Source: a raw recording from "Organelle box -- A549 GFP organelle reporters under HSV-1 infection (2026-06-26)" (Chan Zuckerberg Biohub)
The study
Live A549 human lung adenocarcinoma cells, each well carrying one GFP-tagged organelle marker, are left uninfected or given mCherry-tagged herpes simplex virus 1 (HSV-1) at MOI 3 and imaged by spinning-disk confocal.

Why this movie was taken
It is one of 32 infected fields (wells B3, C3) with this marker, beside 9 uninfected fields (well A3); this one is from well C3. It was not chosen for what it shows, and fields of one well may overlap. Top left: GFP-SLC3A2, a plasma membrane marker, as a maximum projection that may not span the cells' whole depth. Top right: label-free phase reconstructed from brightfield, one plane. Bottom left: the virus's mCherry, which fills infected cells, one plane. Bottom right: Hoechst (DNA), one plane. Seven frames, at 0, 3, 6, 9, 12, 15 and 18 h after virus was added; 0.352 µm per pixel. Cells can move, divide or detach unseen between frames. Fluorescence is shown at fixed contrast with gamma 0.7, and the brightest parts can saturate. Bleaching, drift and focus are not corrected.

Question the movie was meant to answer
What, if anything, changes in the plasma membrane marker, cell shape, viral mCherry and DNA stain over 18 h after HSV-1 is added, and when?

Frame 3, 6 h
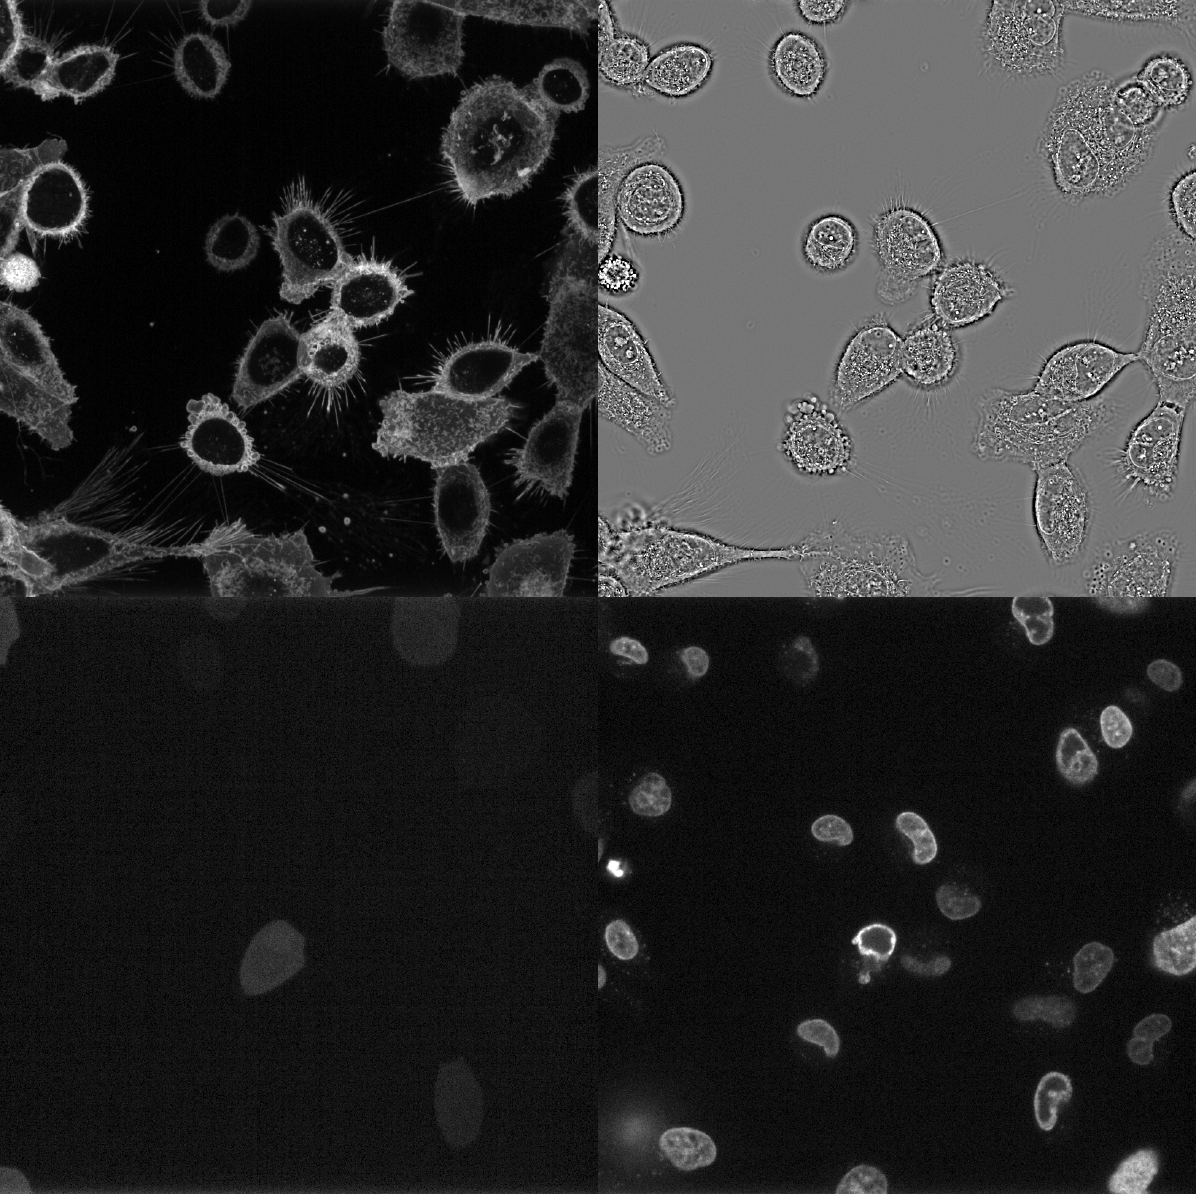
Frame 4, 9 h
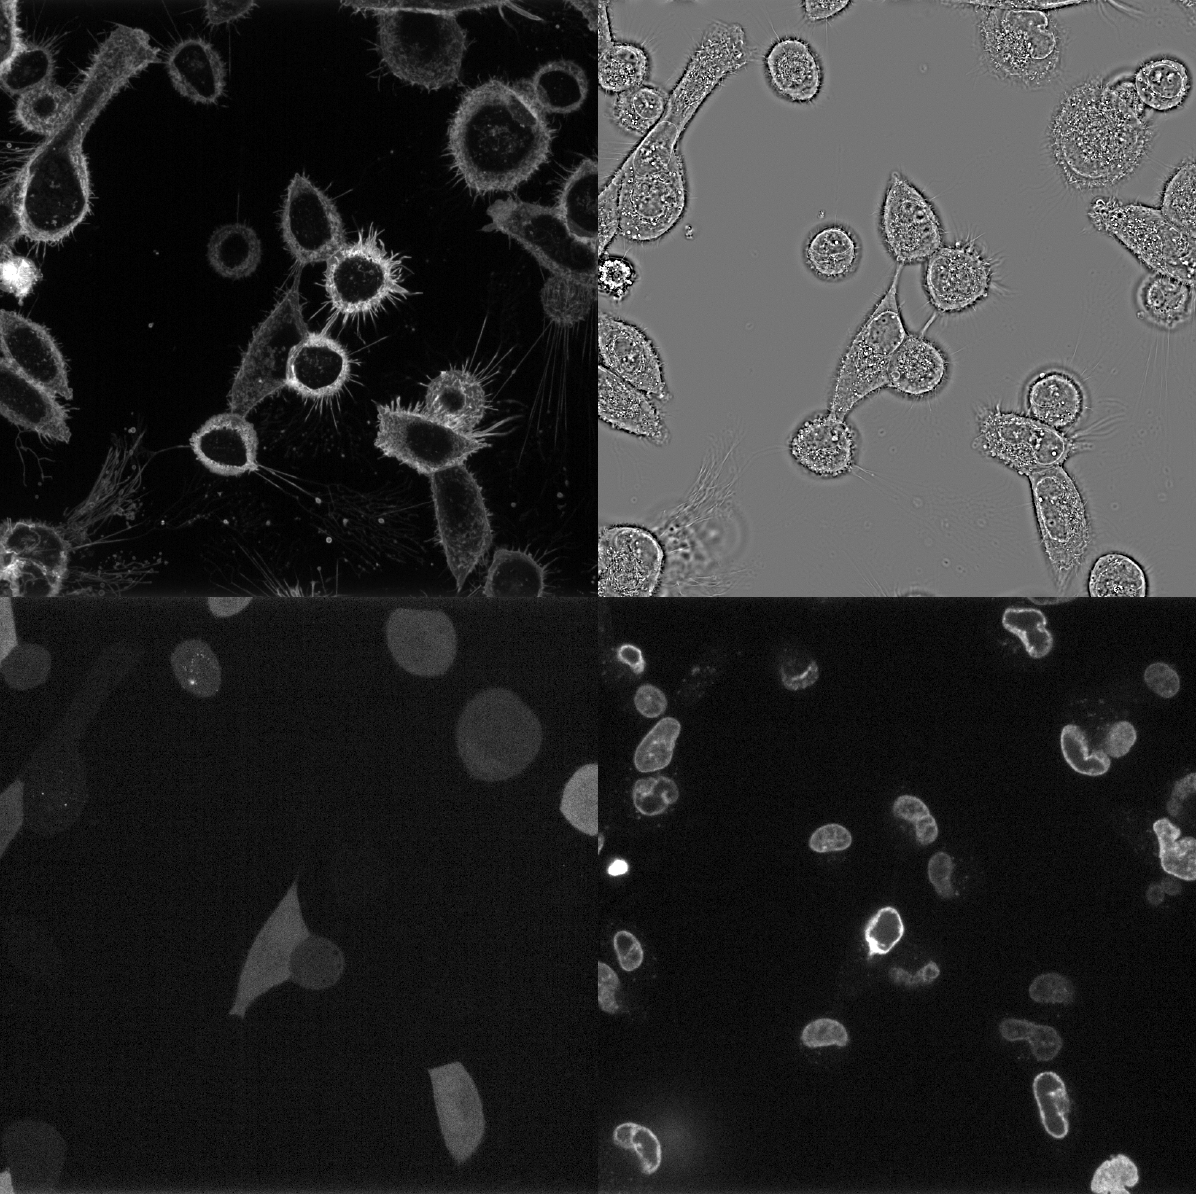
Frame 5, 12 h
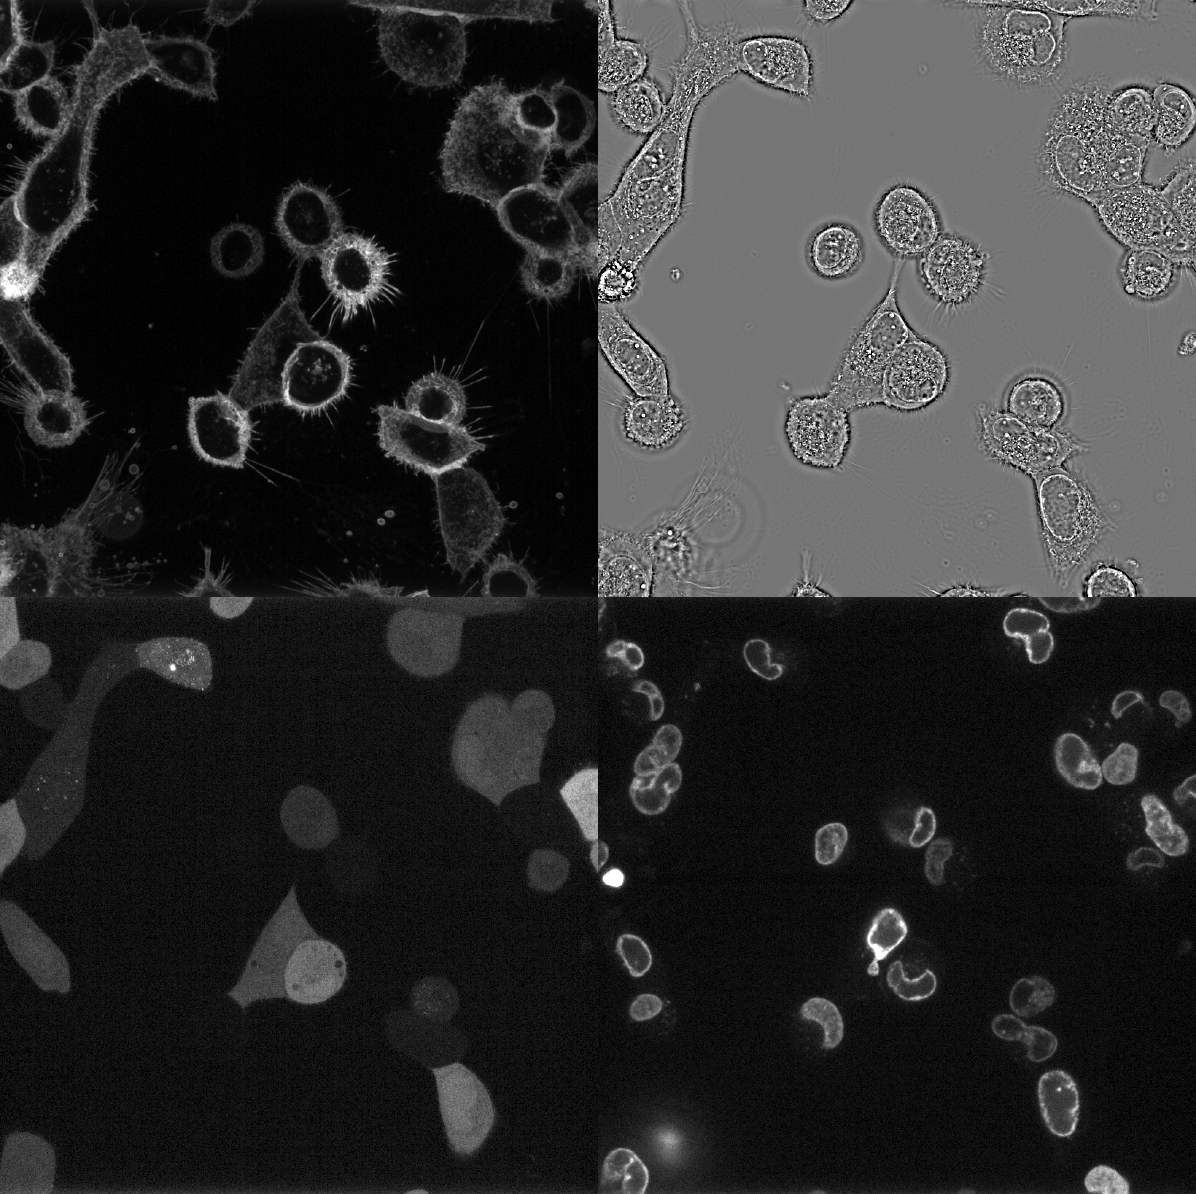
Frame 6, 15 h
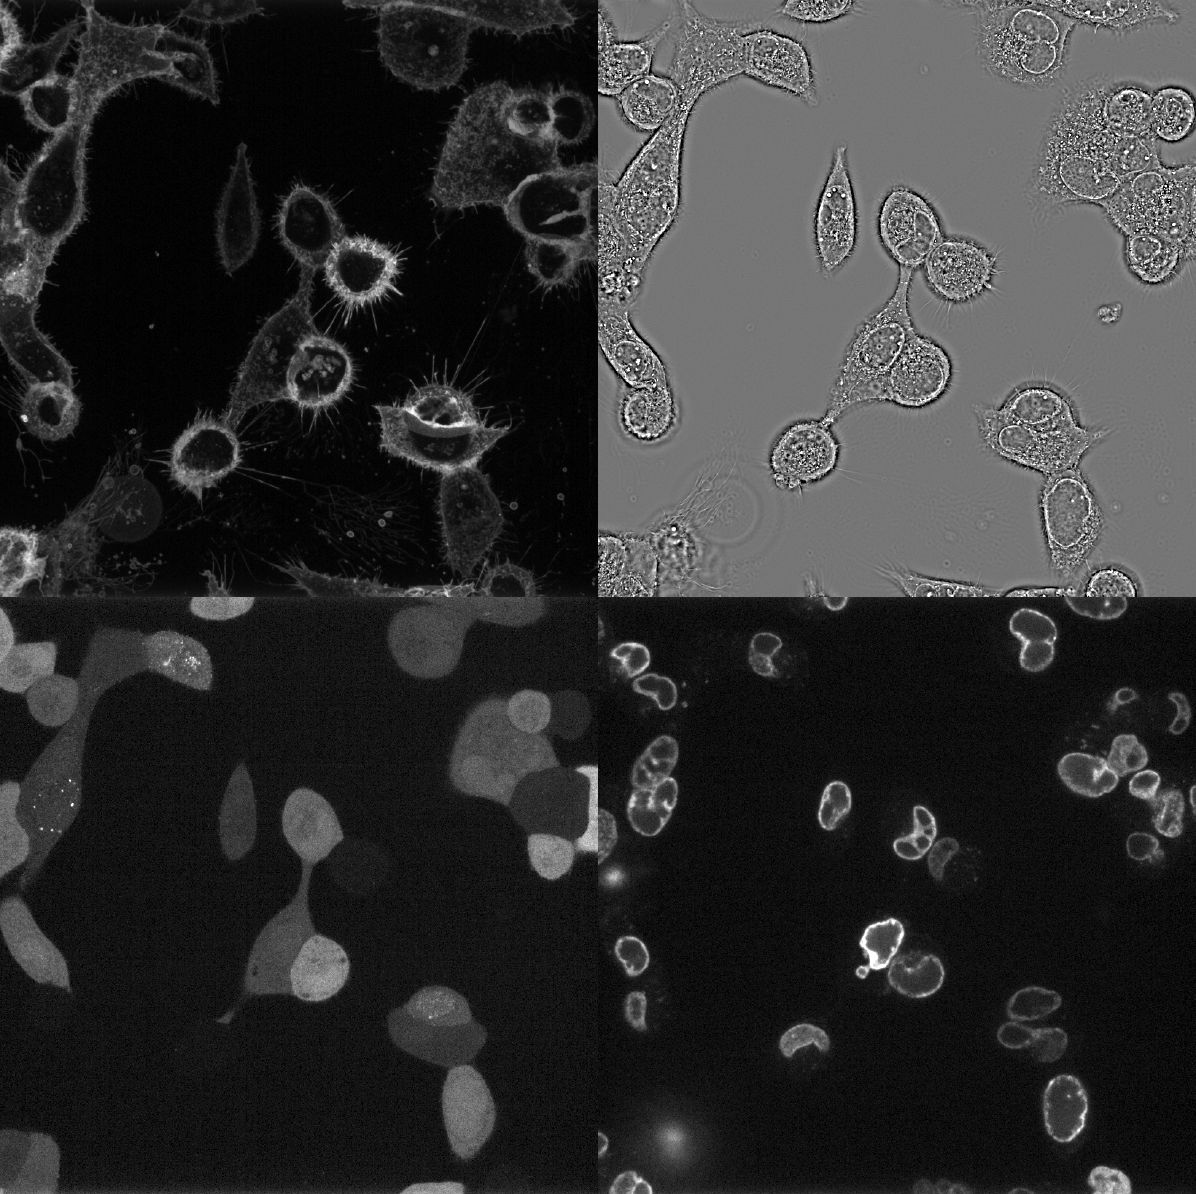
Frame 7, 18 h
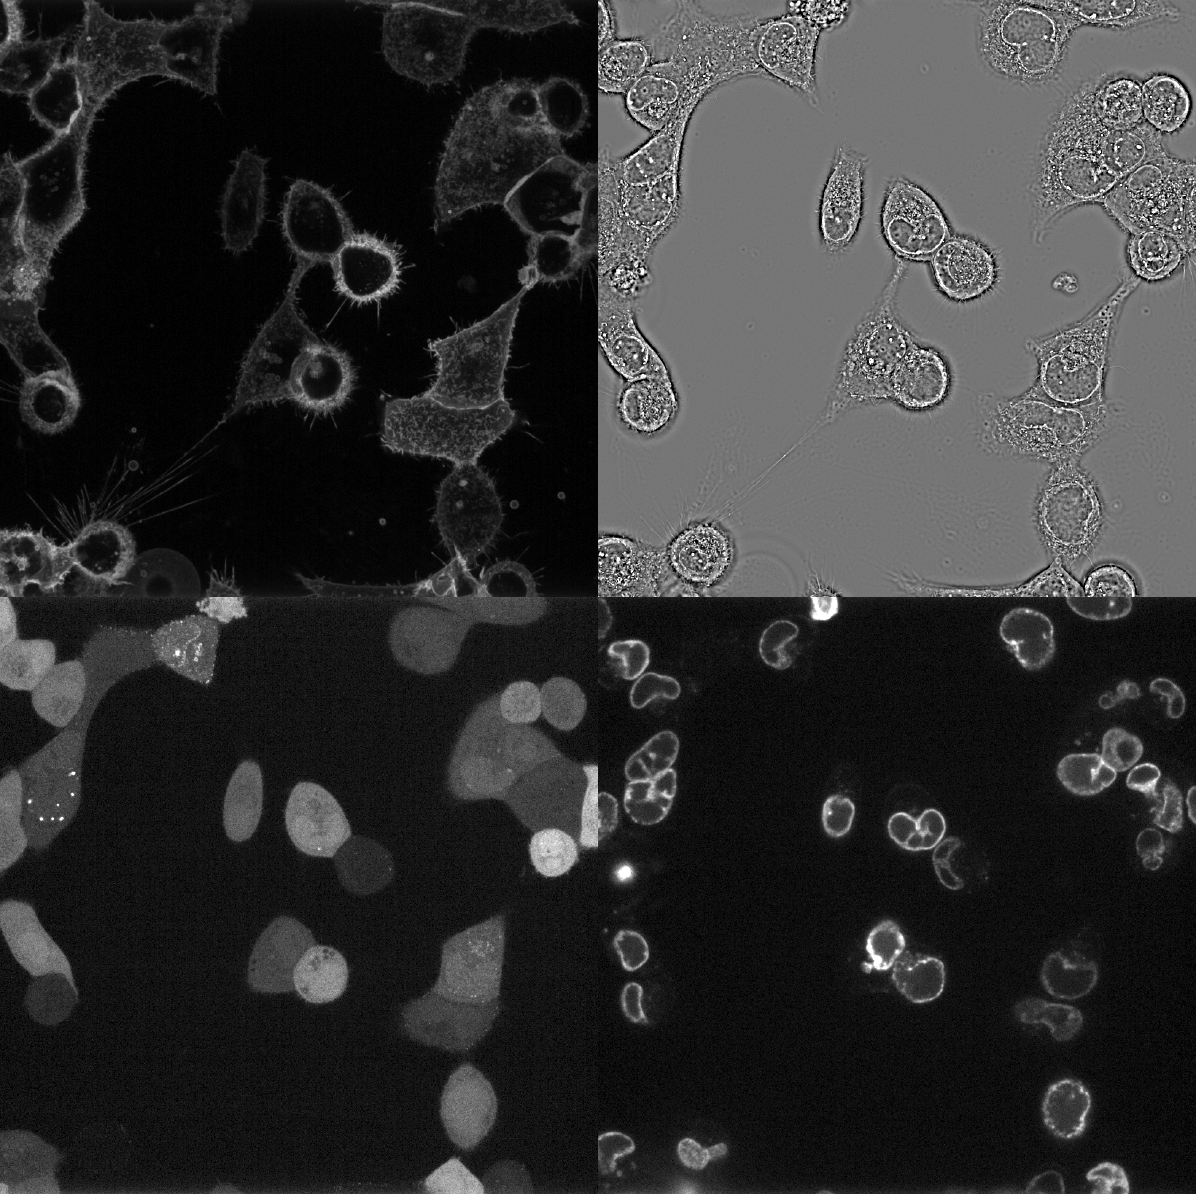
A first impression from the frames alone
Transient internal SLC3A2 cluster in an infected cell whose nucleus is crescent- then ring-shaped. Seen: at 9 h this cell's SLC3A2 is mostly a peripheral ring. At 12 h puncta appear over its centre, at 15 h they are larger patches, and by 18 h they are mostly gone. Its Hoechst is a crescent at 12 h and a near-complete ring at 15 h, and its mCherry rises steeply until 15 h. Established, recalled from memory and to be verified: CD98 heavy chain (SLC3A2 itself) has been reported to be recruited to the nuclear membrane in HSV-1-infected cells, with integrin beta1, for de-envelopment of nucleocapsids (Hirohata et al., J Virol 2015). The marker may therefore be a participant in infection and not a neutral outline. Inference: the patches could be nuclear-membrane domains or invaginations, an endocytic/secretory cluster lying in the nuclear concavity, or folds of the upper surface flattened into the projection. The notes considered only vesicles or folds.

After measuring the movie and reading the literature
Surface protein gathers in blobs inside herpes-infected cells
In four fields of lung cells given herpes simplex virus 1, a tagged protein that normally marks the cell surface showed up in large internal blobs beside or over the nucleus in 15 of 116 cells at 9 h and 43 of 99 at 18 h, but in 0 of 75 cells in two uninfected fields at 18 h, where the view inside cells was poorer.

The tests that would name these structures, the archived GFP z-planes and endosome, Golgi or lamin stains, could not be run here. What follows is location in a projection, and a count.

SLC3A2 (CD98 heavy chain) normally outlines the cell. In the flagged cell a few puncta at 9 h become a cluster at 12 h, larger partly hollow patches at 15 h and one consolidated patch at 18 h, with areas of 1.5, 18.7, 58.5 and 18.1 µm2. The observation is real, though 'mostly gone' is too strong: the cell and field also dim by 18 h.

At 12 h, 136 of 151 patch pixels lie in the hollow of the crescent nucleus and rim overlap is below control. At 15 and 18 h the patches overlie the nucleus with rim overlap above control. GFP is a projection and Hoechst one plane, so late overlap cannot tell 'on the envelope' from 'above or below it'. A rim test with a positive control found only a tiny GFP excess on the Hoechst rim across infected nuclei (+0.0012 to +0.0016; an added 0.01 was readily found). Strong recruitment to the whole nuclear rim is excluded; weak recruitment is not.

The bodies recur. Cells with at least one body of 4 µm2 or more were 15/116 at 9 h and 43/99 at 18 h in four infected fields from two wells, against 1/59 and 0/75 in two uninfected fields from one well. The projection could produce part of this: dorsal membrane hides uninfected interiors, and a pasted cluster was found in 12/56 uninfected against 48/81 infected nuclei. Even so, some uninfected hits would be expected, and 0 of 17 dark-interior uninfected nuclei had one while the pasted cluster was found in 17/17. Within infected fields detection was stable from 9 to 18 h (53/96, 48/81), so the rise is not just visibility. Against this, the rise per dark area is small at the lowest threshold (1.16 to 1.46), and a cruder detector did not separate the groups. Small puncta at 3-6 h may be ordinary endosomes. The population does not decline by 18 h at the main threshold, so 'transient' describes this cell.

The best reading is juxtanuclear clustering of SLC3A2-bearing membrane. The nearest opened paper reports early endosomes gathering beside the nucleus in HSV-1 cells that later round up with indented nuclei. Tomography also found more juxtanuclear vesicles, but smaller ones, so the bodies here may be clusters. A review supports CD98hc at the nuclear membrane, a different location. What is left as new is this protein in these bodies; its route and role are untested. The dataset record has no paper.

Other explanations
1. Nuclear-membrane recruitment of CD98hc (the first reader's lead): about 12% as the main cause of the patches. For: a review reports it in HSV-1-infected cells; focal rim overlap exceeds control at 15 and 18 h; across infected nuclei, GFP is very slightly higher on the Hoechst rim than just inside: +0.0012 (51 of 85), +0.0016 (45 of 67), +0.0014 (54 of 79) at 12, 15, 18 h, p below 0.004. Against: the excess is about a hundredth of the patch signal and flat in time; an added signal of 0.01 was found in 82/85, 65/67 and 78/79 nuclei, so a strong rim is excluded. Bleed-through, blur from the surface membrane or weak true recruitment could give the small excess. Patches at 12 h avoid the rim.
2. Dorsal folds flattened into the projection: about 8%. Against: the focal interior is otherwise dark, and uninfected cells with abundant dorsal texture lack large enclosed bodies.
3. Pre-existing endosomes merely unmasked by rounding: about 9% as the whole story, and a real contributor. For: puncta at 3 h before mCherry; median GFP over nuclei falls from about 0.1 to 0.02-0.04 by 6 h; weak density rise at the lowest threshold. Against: stable detection power from 9 to 18 h with more positive cells; 0/17 dark uninfected nuclei.
4. Non-specific stress or dying-cell vacuoles, or internalised blebs: not separable from explanation 1 of this report without markers or a rounded uninfected control.
5. Saturation, bleaching or fixed-pattern artefact: under 1%.

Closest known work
Nearest opened paper: PMC7948757 (passages), timestamp HSV-1 in fibroblasts. Same: early endosomes (Rab4a) cluster beside the nucleus, then redisperse; late cells round up, form thin protrusions and often have indented nuclei. Differs: cell type and markers; SLC3A2 not in the passages read. What is left as new: SLC3A2 itself in large juxtanuclear bodies, live, in A549.

PMC9262197 (opened, passages): soft X-ray tomography, HSV-1 in U2OS. Same: more juxtanuclear vesicles with time. Differs, and counts against enlargement of single vesicles: mean vesicle width fell. Bodies here may be clusters of small vesicles.

PMC8146395 (opened, passages): review citing Hirohata et al. 2015, CD98hc and beta1 integrin at the nuclear membrane. Same protein and virus; different location. The 2015 paper was not found and not opened.

PMC8262985 (opened, passages): HSV-1 uses recycling endocytic membrane for its envelope; SLC3A2 not in the passages read.

PMC7539533 (opened, passages): surface proteome at 6 h; no SLC3A2 statement returned.

PMC4455107 (abstract only): LAT1-4F2hc on lysosomes without virus, so an internal pool is known.

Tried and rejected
- Nucleus-mask blob detector, absolute threshold: did not support the claim (infected 15-18 h 28/243 nuclei, uninfected 8/140, infected 0 h 21/128). It finds pasted focal patches in most nuclei but also counts surface ruffles and drops patches touching its border.
- Relative-threshold version separates the groups but is confounded by dorsal membrane.
- 'Dark hole' detector found mostly gaps between cells and missed the focal cell.
- First rim test gave no consistent enrichment, had no positive control and failed on the focal cell. The replacement has a positive control and found a tiny but significant rim excess.
- Isolated-body detector misses the focal cell at 15 and 18 h, where patches meet the ring glow, and needs dark surroundings, which favours rounded infected cells (pasted cluster found in 20-25% of uninfected nuclei, 55-59% of infected).
- Gallery reading was by eye and not blinded.

